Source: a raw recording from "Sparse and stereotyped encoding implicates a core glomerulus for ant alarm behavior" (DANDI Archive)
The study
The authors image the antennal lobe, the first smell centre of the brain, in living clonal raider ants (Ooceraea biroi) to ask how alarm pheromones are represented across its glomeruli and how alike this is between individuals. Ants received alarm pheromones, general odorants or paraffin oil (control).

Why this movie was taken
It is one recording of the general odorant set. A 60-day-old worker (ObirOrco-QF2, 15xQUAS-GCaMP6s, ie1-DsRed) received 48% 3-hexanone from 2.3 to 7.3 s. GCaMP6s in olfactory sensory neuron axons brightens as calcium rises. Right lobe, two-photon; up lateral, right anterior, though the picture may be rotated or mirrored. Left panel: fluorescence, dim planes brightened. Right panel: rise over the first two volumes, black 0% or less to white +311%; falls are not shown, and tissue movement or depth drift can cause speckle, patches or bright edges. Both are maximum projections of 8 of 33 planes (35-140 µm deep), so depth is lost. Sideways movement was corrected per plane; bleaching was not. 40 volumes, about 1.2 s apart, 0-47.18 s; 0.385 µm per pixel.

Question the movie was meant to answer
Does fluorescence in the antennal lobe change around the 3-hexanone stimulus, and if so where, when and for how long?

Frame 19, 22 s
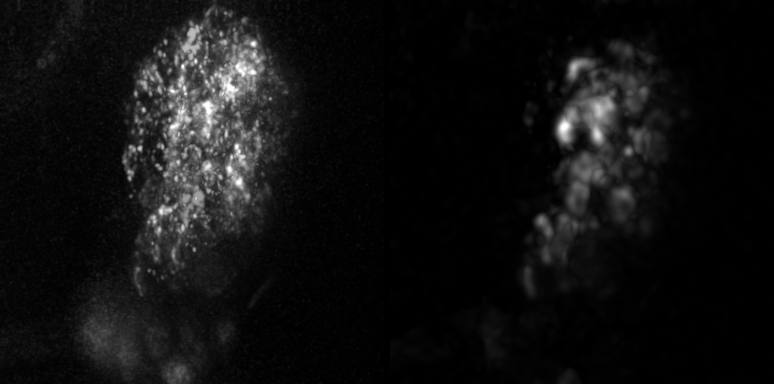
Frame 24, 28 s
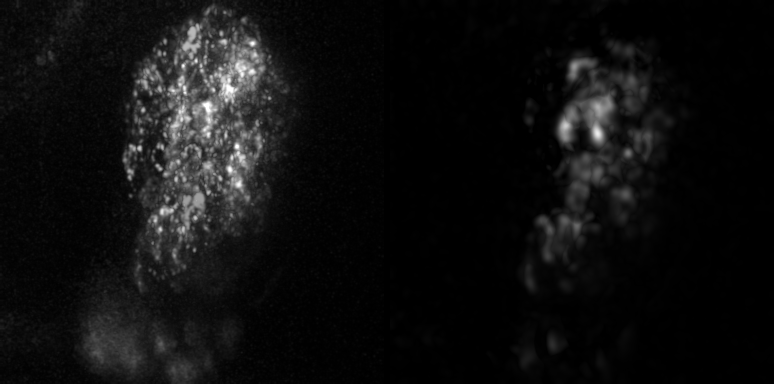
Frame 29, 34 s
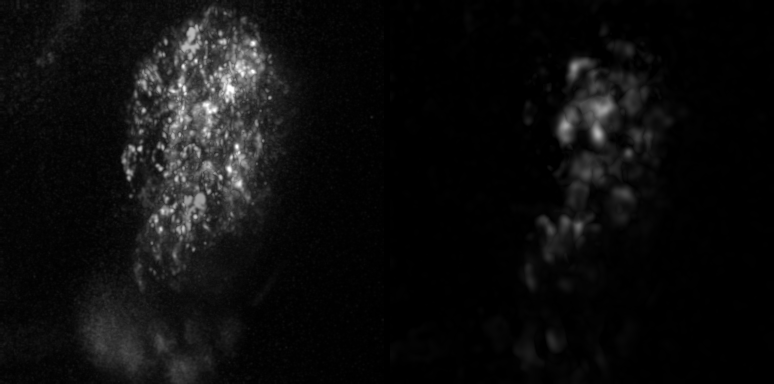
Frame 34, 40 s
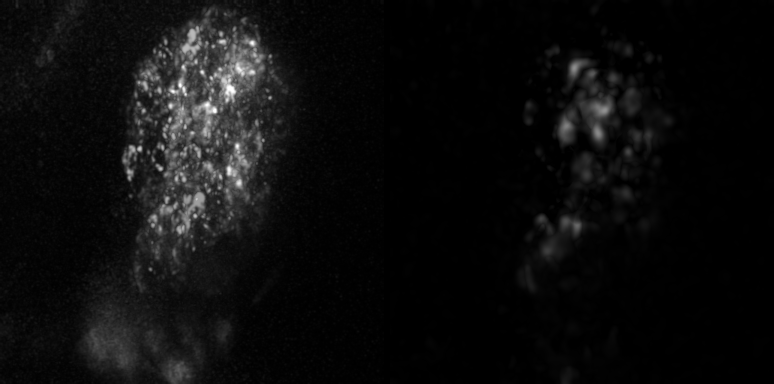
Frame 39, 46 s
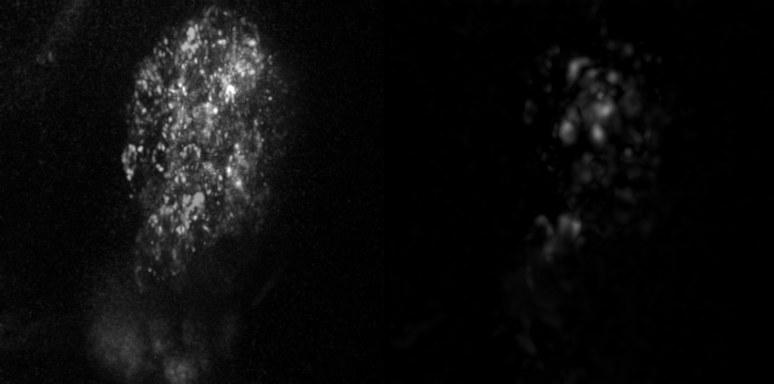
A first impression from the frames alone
Central sensory terminals stay raised for about 40 s after a 5 s odour pulse. Seen: the edge site and arc tip decline in place after about 22 s yet remain near 80% and 145% over baseline at 47 s, while the puncta resemble the baseline arrangement again. Known: GCaMP6s unbinding takes seconds at most, so the indicator alone should not hold this. Inference: the terminals may keep receiving spikes (ketone held in antennal lymph, receptor after-discharge), clear calcium slowly, or be sustained by local presynaptic circuits. A tail this long would blur successive alarm signals in time, or act as a short memory of alarm.

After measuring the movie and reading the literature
Slow fading smell signal in ant brain
In one ant, 4 of 26 responding spots in the brain's first smell centre faded slowly and were still about twice as bright as before, 40 seconds after a strong 5-second odour pulse, but part of that remainder could be tissue drift and the cause was not tested.

What went against the reading comes first. The two named sites did not repeat in the only same-ant trial with the same odour: tissue-matched, the edge reached 14-39% and the tip 62-108%. No movie without calcium signal, no paraffin control and no gas measurement was available, so drift and lingering odour cannot be closed out.

What is seen: when an ant smells a strong odour, calcium rises in the sensory axon endings and then falls back. Here 4 of 26 responding sites, all central, fall back slowly and remain above 50% at the end. The edge goes from the display ceiling to 292% at 22 s and 104% at 47 s; the tip from 308% to 233% to 139%. This is a decline with a time constant of 24-32 s, against a median of 18.5 s over 19 cleanly decaying sites. The left panel agrees, at 2.07 and 1.64 times baseline, with surroundings near 1.0-1.2.

Could processing make it? In part. Both panels are maximum projections of 8 of 33 planes, so a depth shift can change which plane is shown. The puncta only partly return to their starting arrangement (0.91, then 0.49, then 0.73-0.80), and propionic acid in the same ant leaves an equally large late residue (99th percentile 106% against 98%). Up to about 50% of baseline may be drift. The smooth decay in place, and a late map unlike the early-motion map (r 0.11), favour a real tail.

Elsewhere: such a tail appears at 1 of 17 sites in the same-ant repeat, 1 of 25 in ant B and 0 of 13 in ant C, so in 2 of 3 other 3-hexanone movies. It is absent with propionic acid (0 of 6) and with 12% alarm pheromone (0 of 4), whose main sites decay with 13-16 s.

What is untested: the cause. Lingering ketone, after-firing, slow clearance and near-saturation cannot be separated. A link between stronger drive and slower decay is weak (rho 0.36, p 0.13). The indicator alone is unlikely, since other sites fade faster. A memory of alarm is not supported: in flies, post-odour patterns in sensory axons did not predict the past odour, and terminals shorten rather than hold such tails.

The source paper was not readable. The same lab's companion paper, opened, already reports that 3-hexanone responses in one alarm glomerulus decline more slowly in old ants; I did not match it to these sites. What is left as new is a time constant and a site count in one recording: a modest case of a known kind.

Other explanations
1) Mostly depth drift or a lasting tissue shift: for, texture never fully returns, the same-ant repeat has a site (255,54) that rises to 250% and stays with texture correlation to base 0.29, and propionic acid leaves an equal 99th percentile; against, a smooth exponential decay in place from about 300% and a poor match to early motion. About 15% as the main cause; very likely a contributor. 2) Lingering ketone as the largest part of a real tail: for, 48% liquid in the vial; against, neighbouring sites recover with tau 8-18 s, which differing affinity could explain. About 35%; not testable here. 3) Indicator off-rate alone: about 5%; other sites with the same indicator fade faster. 4) Active holding by presynaptic circuits or an alarm memory: about 5%; no evidence for it here. 5) Display or projection: clipping hides the true peak and the maximum over planes can swap planes; the tail lies below the ceiling and is in the left panel too, but that panel is also a maximum projection, so a plane swap is not excluded and counts under rival 1.

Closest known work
Nearest opened: PMC11265976, same species, odour, dose and 40-volume design; reports a slower decline to 3-hexanone in PGb of old ants. Left as new: a time constant (24-32 s), a residual near 100-140% at 40 s after offset, and that it is confined to 4 of 26 sites of one recording. PMC5960692 (opened, passages): Drosophila ORN axons show prolonged calcium after a 10 s pulse, but the post-odour patterns there do not predict past odour identity; other species and shorter scale. PMC4994068 (opened, passages): intense pulses give sustained post-pulse OSN firing for seconds, and presynaptic GABA receptors sharpen it at the terminals, so circuits shorten rather than hold it. PMC6581506 (opened, passages): ORN terminal calcium is sustained during long stimuli; not a post-offset tail. PMC2841603: search hit only, not opened.

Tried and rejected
Clipping or gamma as the cause of the tail (left panel linearised agrees). Bleaching (it would lower the tail; lobe reference end 0.96). Pure drift as the whole cause, not fully excluded. Size at 47 s as proof (rejected). Same-site repeat (tissue shift (+2,+7) px, image r 0.78-0.81): failed; the odour peak maps themselves align best at a quite different shift, so the response pattern changed or the sampled depth did. Dose-like link of peak to tau: not significant. Positive case for the decay measurement: the pheromone site, tau 13-16 s, R2 0.97-0.98; negative case: propionic acid, 0 of 6 clean decays.

